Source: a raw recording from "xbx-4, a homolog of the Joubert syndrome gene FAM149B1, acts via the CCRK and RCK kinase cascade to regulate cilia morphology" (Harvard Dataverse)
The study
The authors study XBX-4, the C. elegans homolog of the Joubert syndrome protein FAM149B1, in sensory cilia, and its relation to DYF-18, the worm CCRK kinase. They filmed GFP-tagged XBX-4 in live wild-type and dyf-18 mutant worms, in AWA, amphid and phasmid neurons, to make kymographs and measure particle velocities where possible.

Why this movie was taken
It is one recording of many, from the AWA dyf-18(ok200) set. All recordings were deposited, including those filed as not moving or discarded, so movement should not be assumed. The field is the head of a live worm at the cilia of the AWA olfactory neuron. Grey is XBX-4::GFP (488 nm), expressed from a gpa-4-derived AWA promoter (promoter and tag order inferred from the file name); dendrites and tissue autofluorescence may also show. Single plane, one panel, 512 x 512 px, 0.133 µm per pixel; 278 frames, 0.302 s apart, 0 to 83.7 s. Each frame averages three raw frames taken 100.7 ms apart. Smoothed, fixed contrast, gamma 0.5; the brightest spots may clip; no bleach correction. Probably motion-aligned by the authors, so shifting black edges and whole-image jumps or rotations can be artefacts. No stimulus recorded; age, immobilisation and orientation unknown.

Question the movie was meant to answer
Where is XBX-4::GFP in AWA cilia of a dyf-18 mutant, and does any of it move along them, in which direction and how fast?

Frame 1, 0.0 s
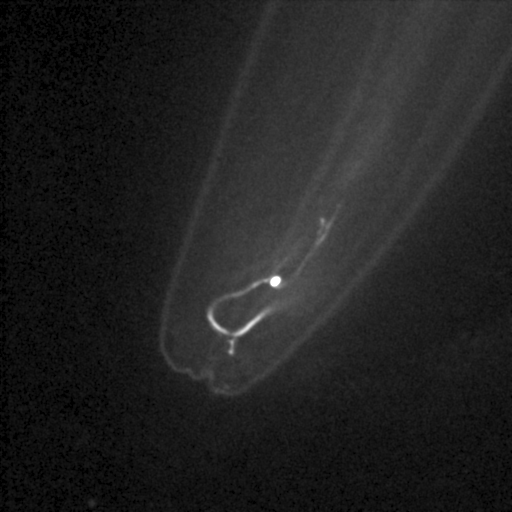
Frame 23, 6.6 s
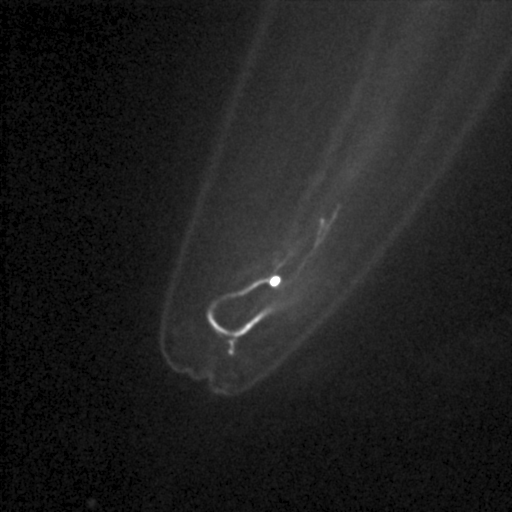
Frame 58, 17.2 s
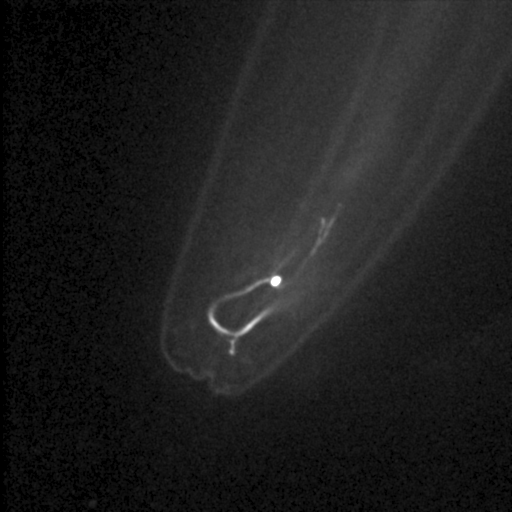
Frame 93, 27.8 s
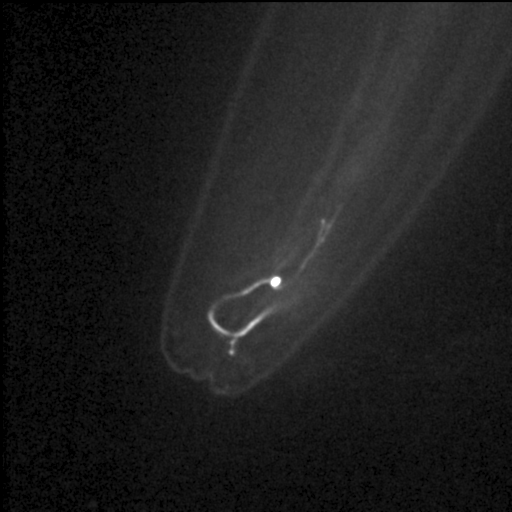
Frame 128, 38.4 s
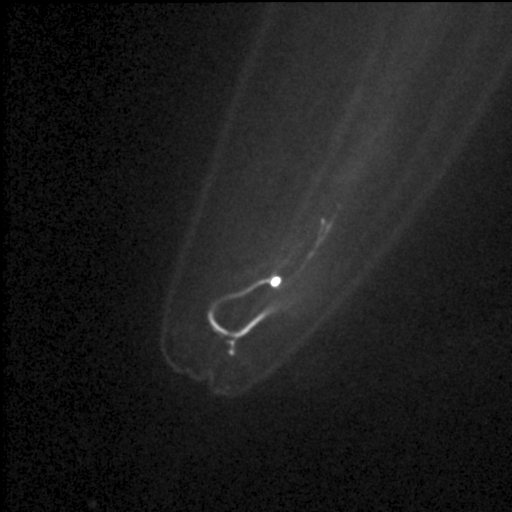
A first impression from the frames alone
Some XBX-4 may pass the accumulation without stopping. Seen in earlier tracking: runs near the end of the loop tend to be followed about 2.4 s later by runs in the faint process about 5 µm on, more clearly before 43 s. That lag corresponds to roughly 2 µm/s, close to the speed measured in the faint process. Inference: if the link is real, some trains cross the accumulation with little or no dwell, so it would be a side pool or bypassed store, not an end point. This bears on whether it is a tip. Frequent runs can correlate by chance, and the accumulation may be clipped, which hides the crossing itself.

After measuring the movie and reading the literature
Cilium protein passes a bright clump without stopping
In one mutant worm, 28 of 36 pulses of a cilium protein arriving at a bright clump were followed, within a second or two, by a signal in one of two thin branches behind it (about 16 expected by chance), so the clump is probably not the end of the line.

Two limits come first. The crossing rests on one animal: of five other movies, only one had the same layout, and its test was null with a failed control. And no photoconversion or z-stack exists, so identity of the molecules and depth of the ball are untested.

In this dyf-18 mutant, XBX-4::GFP marks a curled AWA cilium that reaches, in projection, a very bright ball with two faint processes behind it. Traffic is nearly one-way: about 0.7 µm/s in most of the loop, 1.6 at its end, and about 2 in both processes. The speed-up starts before the ball.

Of 36 trains counted at the loop end, 28 were followed at the expected delay by strong signal in at least one process, against 16 by chance. In reverse, 21 of 25 upper-left and 16 of 18 right trains had raised loop-end signal at the predicted moment. The lags, 2 and 5 frames, repeat in both halves of the movie and are the highest peaks among all lags tested, P 0.0007 and 0.006. Pairing loop and processes from different halves gives nothing. Lags lengthen along each process, as travel predicts and flicker does not; skipping registration changes nothing, and the windows lie outside the clipped core. Averaging three raw frames limits timing to about 0.3 s but cannot create a directed lag. Remaining dwell is about zero for the upper-left route and at most about 0.4 s for the right. Single streaks can be followed past the ball's edge, clearly into the upper-left process, less often into the right.

Evidence against: simple peak matching fails for the right process in both halves and for the upper-left in the first; the right-triggered average is not significant across all lags; the strict right count is 8 of 18, P 0.057; and signal further back in the loop does not predict either process. Matching within the loop, with no ball, is also poor (10 of 25), so these failures partly reflect crowded trains.

The first reader's hint is thus real, with corrections: two routes with different lags, and no stronger link before 43 s. Branch choice is not shown to be exclusive, and the crossing fraction is unknown.

What the ball is remains inference. A store at a fork fits best, but projection could place an unrelated bright object beside the fibre.

The source paper could not be opened. The nearest paper opened, PMC11593760, analysed AWA transport only in the proximal stalk. Trains passing static signal is ordinary; only the bypassed fork-side pool in this cell and mutant was not found in print.

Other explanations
1. Chance correlation of frequent runs. Against: same lags in both halves; any-lag P 0.0007 (L), 0.006 (R); cross-half pairings about 0. For: peak matching failed for R, and the R-triggered average is 0.10 for any lag. About 3% for L, 10% for R.
2. Flicker, focus, alignment or clipping artefact. Against: would peak at lag 0, but peaks are at 2 and 5 frames and move to 4 and 14 further along; same without registration; measured outside the clipped core. About 3%.
3. The fibre runs beside or above a separate bright object, overlapped by single-plane projection. For: L passes its upper-left edge and R leaves from its lower edge; core clipped. Passage would be real, but 'store' wrong. About 30-35%.
4. The ball is a tip or reservoir that releases new trains after arrivals. For: 031 has a ball ending a process. Against: little time (0-0.4 s), continuous streaks into L. Fast triggered release is not strictly excluded, especially for R. About 10%.
5. The ball is the ciliary base and the rear processes are PCMC/dendritic branches (described for AWA in PMC11593760, PMC9391949). Against: one-way motion speeding up from the loop start; out-of-focus mass next to the loop start in 018. About 10%.

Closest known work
- PMC11593760 (opened, passages; nearest): AWA IFT velocities and PCMC branches at the AWA base. Same cell. Methods: AWA IFT analysed only through the proximal stalk. Left as new: runs past a bright accumulation into two distal processes, for XBX-4, in dyf-18.
- PMC9391949 (opened, passages): dyf-18(ok200) AWA morphology, dendritic branches marked; AWA lacks clearly demarcated middle and distal segments. Static only.
- PMC13126320 (opened, passages): xbx-4 behaviour; no transport in the passages read.
- PMC11217292 (opened, passages): dyf-5 mutations suppress hyperactive OSM-3; different question.
- PMC8500422 (abstract only): IFT proteins overaccumulate at bulged tips after loss of ICK/CCRK-pathway function; at a tip, not passed.
- PMC5662288 (abstract only): Chlamydomonas trains split and mix at the tip.
- PMC3555962 (abstract only): slow middle and faster distal IFT; same slow-then-fast order.

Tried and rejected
- Constant-speed slant from mid-loop directly to loop end gave scattered peaks, because trains accelerate; shorter windows used instead.
- Mid-loop (22 px before the loop end) to R or L: not significant.
- Simple peak matching: not significant for R in either half, nor for L in the first.
- R-triggered average is not significant over all lags (P 0.10); R top-quartile count 8/18, P 0.057.
- Exclusive branch choice: not claimed; 'both' is not below chance.
- Crossing in 018: null, and its control failed.
- Core intensity of the ball: clipped.
- Circular-shift P values of 0 in a check not relied on: few independent shifts. The same caution applies to the rolled control in a check.

